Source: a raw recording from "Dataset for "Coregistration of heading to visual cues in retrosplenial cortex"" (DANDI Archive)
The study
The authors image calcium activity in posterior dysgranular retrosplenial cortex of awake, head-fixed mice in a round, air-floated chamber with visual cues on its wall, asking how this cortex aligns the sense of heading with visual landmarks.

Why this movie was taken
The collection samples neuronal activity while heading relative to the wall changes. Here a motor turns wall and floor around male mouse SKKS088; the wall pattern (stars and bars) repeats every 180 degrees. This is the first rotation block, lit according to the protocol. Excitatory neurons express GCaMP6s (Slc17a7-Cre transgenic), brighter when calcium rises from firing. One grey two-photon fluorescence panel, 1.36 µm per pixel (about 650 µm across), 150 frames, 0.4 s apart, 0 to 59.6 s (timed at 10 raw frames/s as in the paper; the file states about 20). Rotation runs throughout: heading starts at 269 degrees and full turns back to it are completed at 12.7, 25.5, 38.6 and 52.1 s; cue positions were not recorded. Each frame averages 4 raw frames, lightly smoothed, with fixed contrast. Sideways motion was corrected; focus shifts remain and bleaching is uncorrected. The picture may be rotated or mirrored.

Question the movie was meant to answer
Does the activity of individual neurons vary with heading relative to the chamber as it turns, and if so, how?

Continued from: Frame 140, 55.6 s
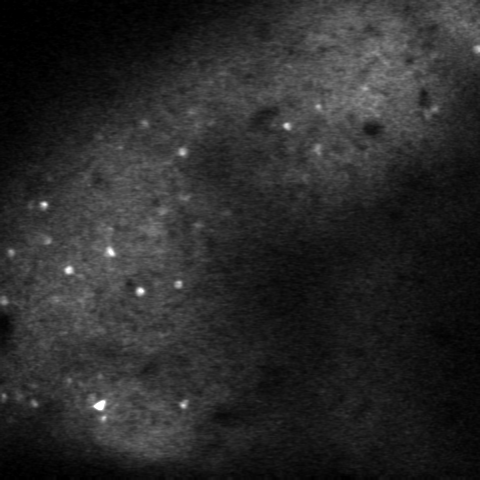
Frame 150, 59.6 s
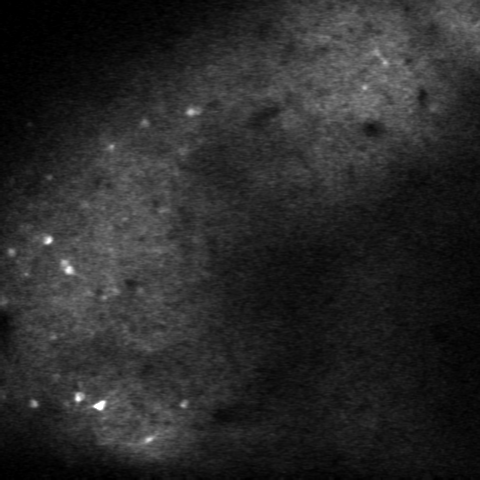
Two neighbouring left-hand neurons probably fire together about half a turn into the fifth rotation. Both somata are faint or absent at 57.6 s and bright by 58.4 s, while the bright cell touching one of them barely changes. The neuropil texture is nearly unchanged, so a burst fits better than a focus shift. The outer of the two also rose at 45.2 s, near the same heading one turn earlier. Of the left-hand cells bright at 55.6 s, none shows a clear new rise near 58 s, and others there and in the upper group fade gradually.

The wedge-shaped neuron stays saturated, so its expected half-turn rise near 59 s cannot be tested. Beside it a soma appears by 59.6 s. It peaked at 46.4 s near this heading, but also near 38 s at another, so its return is weak evidence for tuning. A bright process sharpens below them at the same time.

Overall, individual neurons vary strongly in activity. The best hint of cue drive is not the wedge-shaped cell but a loose half-turn rhythm across many neurons, including an outer-edge cell that rose at four successive half-turns, and shared state could also produce it.

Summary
Retrosplenial cortex combines visual landmarks with head-direction signals. In a fixed-head mouse, the turning chamber supplies vision, and perhaps floor cues, without normal vestibular input. Excitatory neurons report their firing through GCaMP6s, whose slow decay smears neighbouring headings.

The active cells were sparse and changed repeatedly. A depth shift contributed in the first seconds and perhaps briefly near 28 and 39 s, but most turnover was probably firing: steep rises far outnumbered steep falls, somata faded gradually, and the dark holes and neuropil texture stayed steady. Many neurons brightened together with the neuropil, near 1.6, 21, 28 to 30, 35, 41 and 49 s, then quietened, most clearly at 44.4 s.

The wedge-shaped neuron at the bottom of the left-hand group burst repeatedly, rising near 12, 19, 22, 31, 37, 47 and 52 s, and was still saturated at 59.6 s.

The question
The movie answers it partly. Activity across neurons followed a loose half-turn rhythm: this explained about 9% of variance on average, against about 4 to 5% for a full turn, and its phase agreed between early and late turns better than at unrelated periods. It persisted, weaker and with varied preferred headings, after the shared signal was removed. A wall repeating every 180 degrees predicts this, and in rats many dysgranular retrosplenial cells take on the symmetry of their surroundings (PMC9761682). The clearest cell, at the outer left-hand edge, rose near 28, 35, 41 and 48 s, but missed the half-turns near 21 and 54 s. The wedge-shaped cell was not tuned: its onsets spread through the cycle.

Cue drive is not established. A second recording of this site, whose heading log never changed, shows the wedge-shaped cell bursting irregularly and shared waves about every 7 s, so arousal or running could set a similar rhythm; that log may, however, be faulty. There are under five turns, cue positions are unknown, and the single cells were picked after viewing.

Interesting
1. An outer-edge left-hand neuron rose at four successive half-turns from 28 s. It may respond to a wall cue, or ride the shared waves. Confidence is low. Test: change rotation speed and direction, and remove one cue; a cue-driven rise should keep its heading, not its period.

2. Most somata dimmed by 44.4 s, with neuropil down about a fifth since 41.2 s. Local firing and its inputs probably fell together. Confidence is moderate that this is activity, low on the cause. Test: a calcium-independent red label to track depth, plus pupil and running records.

3. The wedge-shaped neuron showed processes at 31.6 and 38.0 s, which faded by 40.8 s while its soma stayed saturated. Calcium may enter proximal dendrites during strong bursts and clear faster there. Confidence is moderate for strong firing, low for dendritic clearance, because a saturated soma hides its own decay. Test: fast imaging of soma and dendrites at several depths with electrical recording.

